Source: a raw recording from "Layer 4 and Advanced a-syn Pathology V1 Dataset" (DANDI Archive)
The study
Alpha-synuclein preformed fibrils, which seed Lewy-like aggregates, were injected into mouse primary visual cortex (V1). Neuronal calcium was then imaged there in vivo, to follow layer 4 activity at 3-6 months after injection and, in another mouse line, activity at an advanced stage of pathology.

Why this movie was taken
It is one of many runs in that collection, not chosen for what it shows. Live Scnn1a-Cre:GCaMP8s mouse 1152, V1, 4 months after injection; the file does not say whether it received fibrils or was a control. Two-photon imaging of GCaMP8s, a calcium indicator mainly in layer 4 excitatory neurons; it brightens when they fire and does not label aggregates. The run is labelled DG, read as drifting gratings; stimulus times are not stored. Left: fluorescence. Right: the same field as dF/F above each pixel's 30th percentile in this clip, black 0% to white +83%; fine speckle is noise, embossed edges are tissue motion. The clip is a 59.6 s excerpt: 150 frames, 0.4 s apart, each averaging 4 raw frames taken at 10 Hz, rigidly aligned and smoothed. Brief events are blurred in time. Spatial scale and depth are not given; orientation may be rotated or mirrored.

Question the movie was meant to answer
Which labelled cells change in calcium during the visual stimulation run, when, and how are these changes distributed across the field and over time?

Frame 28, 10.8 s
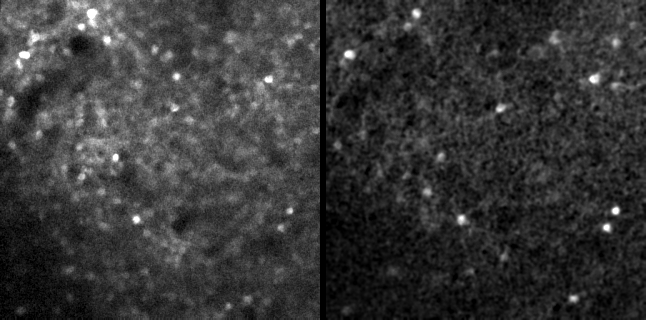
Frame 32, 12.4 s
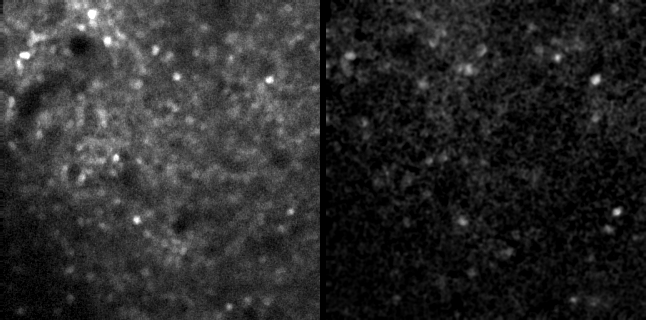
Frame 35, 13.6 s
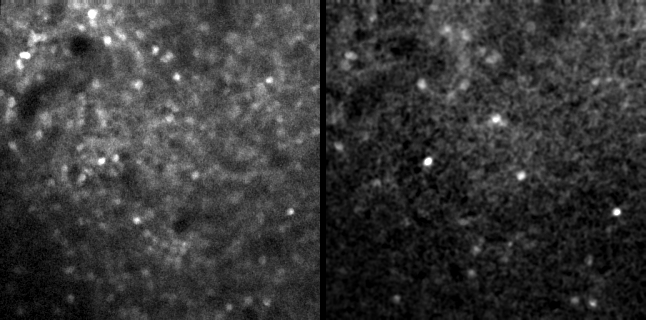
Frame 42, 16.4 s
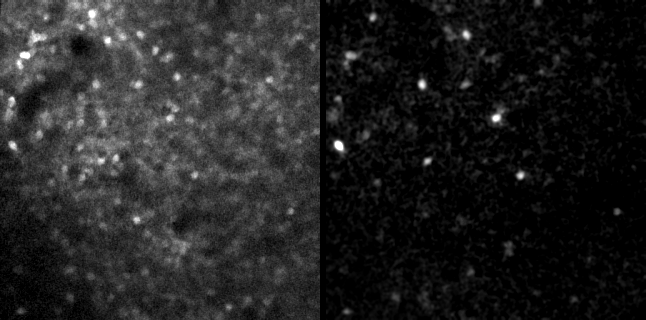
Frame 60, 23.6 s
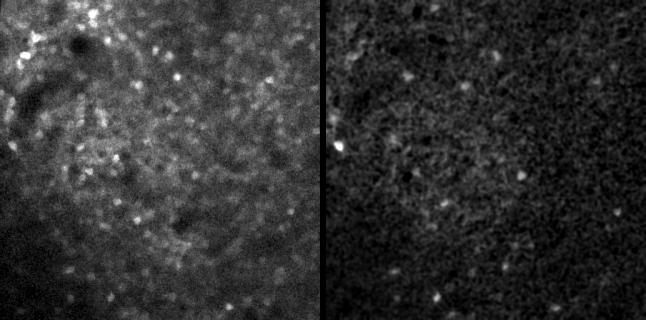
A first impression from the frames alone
Two distant neurons are repeatedly active together while the neighbour touching one of them keeps a different schedule. Seen: the neuron below the middle and the lower member of the lower-right pair are both up at 6.8 s, at 10.0-10.8 s, around 27.2-28.8 s and at 42.4-44.4 s. The earlier notes linked them only at 27-29 s and 41 s. The upper member of the lower-right pair is instead up alone around 13.6-15.2 s and 18.4-22.0 s, although it overlaps them at 10.0-10.8 s. Knowledge: mouse V1 preferences are intermixed, and cells with like tuning can be preferentially connected. Inference: these two cells may belong to a small ensemble with a shared preferred grating or recurrent link, and distance predicts co-activity poorly here. Three epochs are still few, and the cells were picked by eye.

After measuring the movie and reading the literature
Two distant visual neurons share one activity schedule
In one minute of imaging, two far-apart neurons in a mouse's visual cortex brightened together in four bouts while a close neighbour of one of them kept a different schedule; why they did so cannot be tested here, and such scattered partnerships are common and already well known.

Cause cannot be tested: stimulus times are not stored, the full run was not available, and this mouse's other movies show fields that could not be registered. What follows concerns one pair in one 60 s clip.

The reader's observation holds. Neuron A, below the middle, and neuron B, the lower cell of the right-hand pair, lie 144 px apart and are raised together in 4 of 4 named bouts, with a fifth small shared step at 4.4 s. C, 19 px from B, is active at 1, 9-11, 13-14 and 18-23 s. Correlation is 0.75-0.79 for A-B, 0.05-0.14 for A-C and 0.13-0.22 for B-C. "Touching" is wrong: the cells are about 6 px wide, three diameters apart.

The coupling is not shared background. With neuropil, brightness, population mean, residual shifts and trend removed, r is 0.76, rank 15 of 3,003 pairs, or 0.81, rank 7, in the right panel, which avoids A's clipping. None of 20,000 surrogates matched it. Against it: the pair was picked by eye and mostly fails the limit for the best of all pairs; r is 0.32 outside the bouts, and A is up alone in 15 frames.

Nor is it special. Three of 76 other cells follow both neurons, and given those three the A-B correlation drops to 0.41. A differing neighbour is usual: 69 of 103 pairs closer than 30 px have r below 0.2. In 6 of 6 movies distant pairs with r above 0.6 exceed the shifted-trace expectation, both spontaneous runs included. Distance is a weak predictor, not an irrelevant one: without annulus subtraction residual correlation falls from 0.062 to -0.021, and several other movies show higher values for the nearest pairs.

Shared visual preference is one inference. Field fluorescence has a 4.0 s rhythm in 4 of 4 grating runs and 0 of 2 spontaneous runs, and A and B agree from cycle to cycle. But bouts outlast a cycle, cell onsets are not locked to it, no trial order repeats, and distant coupling occurs without stimulation. Internal state fits about as well; a direct link is unsupported. Averaging and smoothing lengthen events but apply equally to C; a short excerpt may over-represent a few bouts. Nothing bears on alpha-synuclein.

The record reports no such analysis and no paper was found. The nearest opened paper, PMC4040453, already reports that preferred direction is unrelated to intersomatic distance; PMC4974656 adds weak local clustering and PMC8376248 coactive ensembles with and without stimulation. What remains is one ordinary example.

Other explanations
1. Neuropil, brightness or motion: against, r AB survives regression and the nearer C does not share it. About 3%.
2. Chance pick among many pairs of slow traces: for, chosen by eye, four bouts, mostly fails the best-of-all-pairs limit; against, 0 of 20,000 surrogates for this named pair and several times more such pairs than expected. About 5%.
3. Direct link between A and B: partial correlation given three group members drops to 0.41 but is not zero; 0.4 s frames and peak lag 0 cannot show a link. Under 5% as main cause.
4. Shared arousal, running or eye movement: for, long bouts, and excess distant coupling in spontaneous runs; against, population-mean regression leaves r AB unchanged and C does not follow. No behaviour record. Counted within the internal-state 40%.
5. Fibril pathology: untestable, treatment not stated. Under 5%.
6. A and B as parts of one cell: compact spots 144 px apart, A-only frames. Under 2%.
7. Processing: averaging 4 raw frames and smoothing lengthen events and raise slow correlations for all pairs, and hide order below 0.4 s, but apply equally to C, which is not correlated. dF/F baseline affects each pixel separately. A 60 s excerpt can over-represent a few shared bouts; this cannot be excluded. Projection is not involved (single plane), though out-of-plane light is possible.

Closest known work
Nearest: PMC4040453 (passages opened): mouse V1 two-photon imaging; preferred-direction difference and signal correlation do not depend on intersomatic distance, noise correlation does. Same: distant cells may share, and near cells differ in, response schedule. Differs: population statistics with known stimuli. Left as new here: nothing beyond one more example, in a layer 4-targeted line.
PMC4974656 (passages opened): tuning similarity in mouse V1 falls with a length constant of about 38 um, despite substantial diversity. Same: the weak distance dependence seen without annulus subtraction; differs: measured tuning and known scale.
PMC8376248 (passages opened): coactive layer 2/3 V1 ensembles in spontaneous and evoked activity, found with circular-shift surrogates. Same: coactive groups in both conditions; differs: layer, weeks of data.
PMC8643497 (passages opened): fibril-seeded mice, S1 layer 2/3; pair correlations raised during whisking, unchanged at rest. Differs: area, layer, known treatment.
PMC5746254 and PMC10054929 (abstract openings only): like-to-like connectivity, relevant only to the untested link.

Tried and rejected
First segmentation excluded A through my own saturation filter, so a wrong cell was used and gave r about -0.04; redone and checked on the right panel. Spatial clustering of the six best partners: not significant (P 0.11, 0.12). Repeating trial order: none. Cell-onset locking to 4 s: below permutation level in five of five movies tested. A/B onset phases in the 4 s cycle (0.4, 2.4, 2.0, 0.8 s): too few. Registration to this mouse's other movies failed. Withdrawn from my first draft: that correlation shows little or no fall with distance in all movies (contradicted by), and that it is flat here regardless of method.

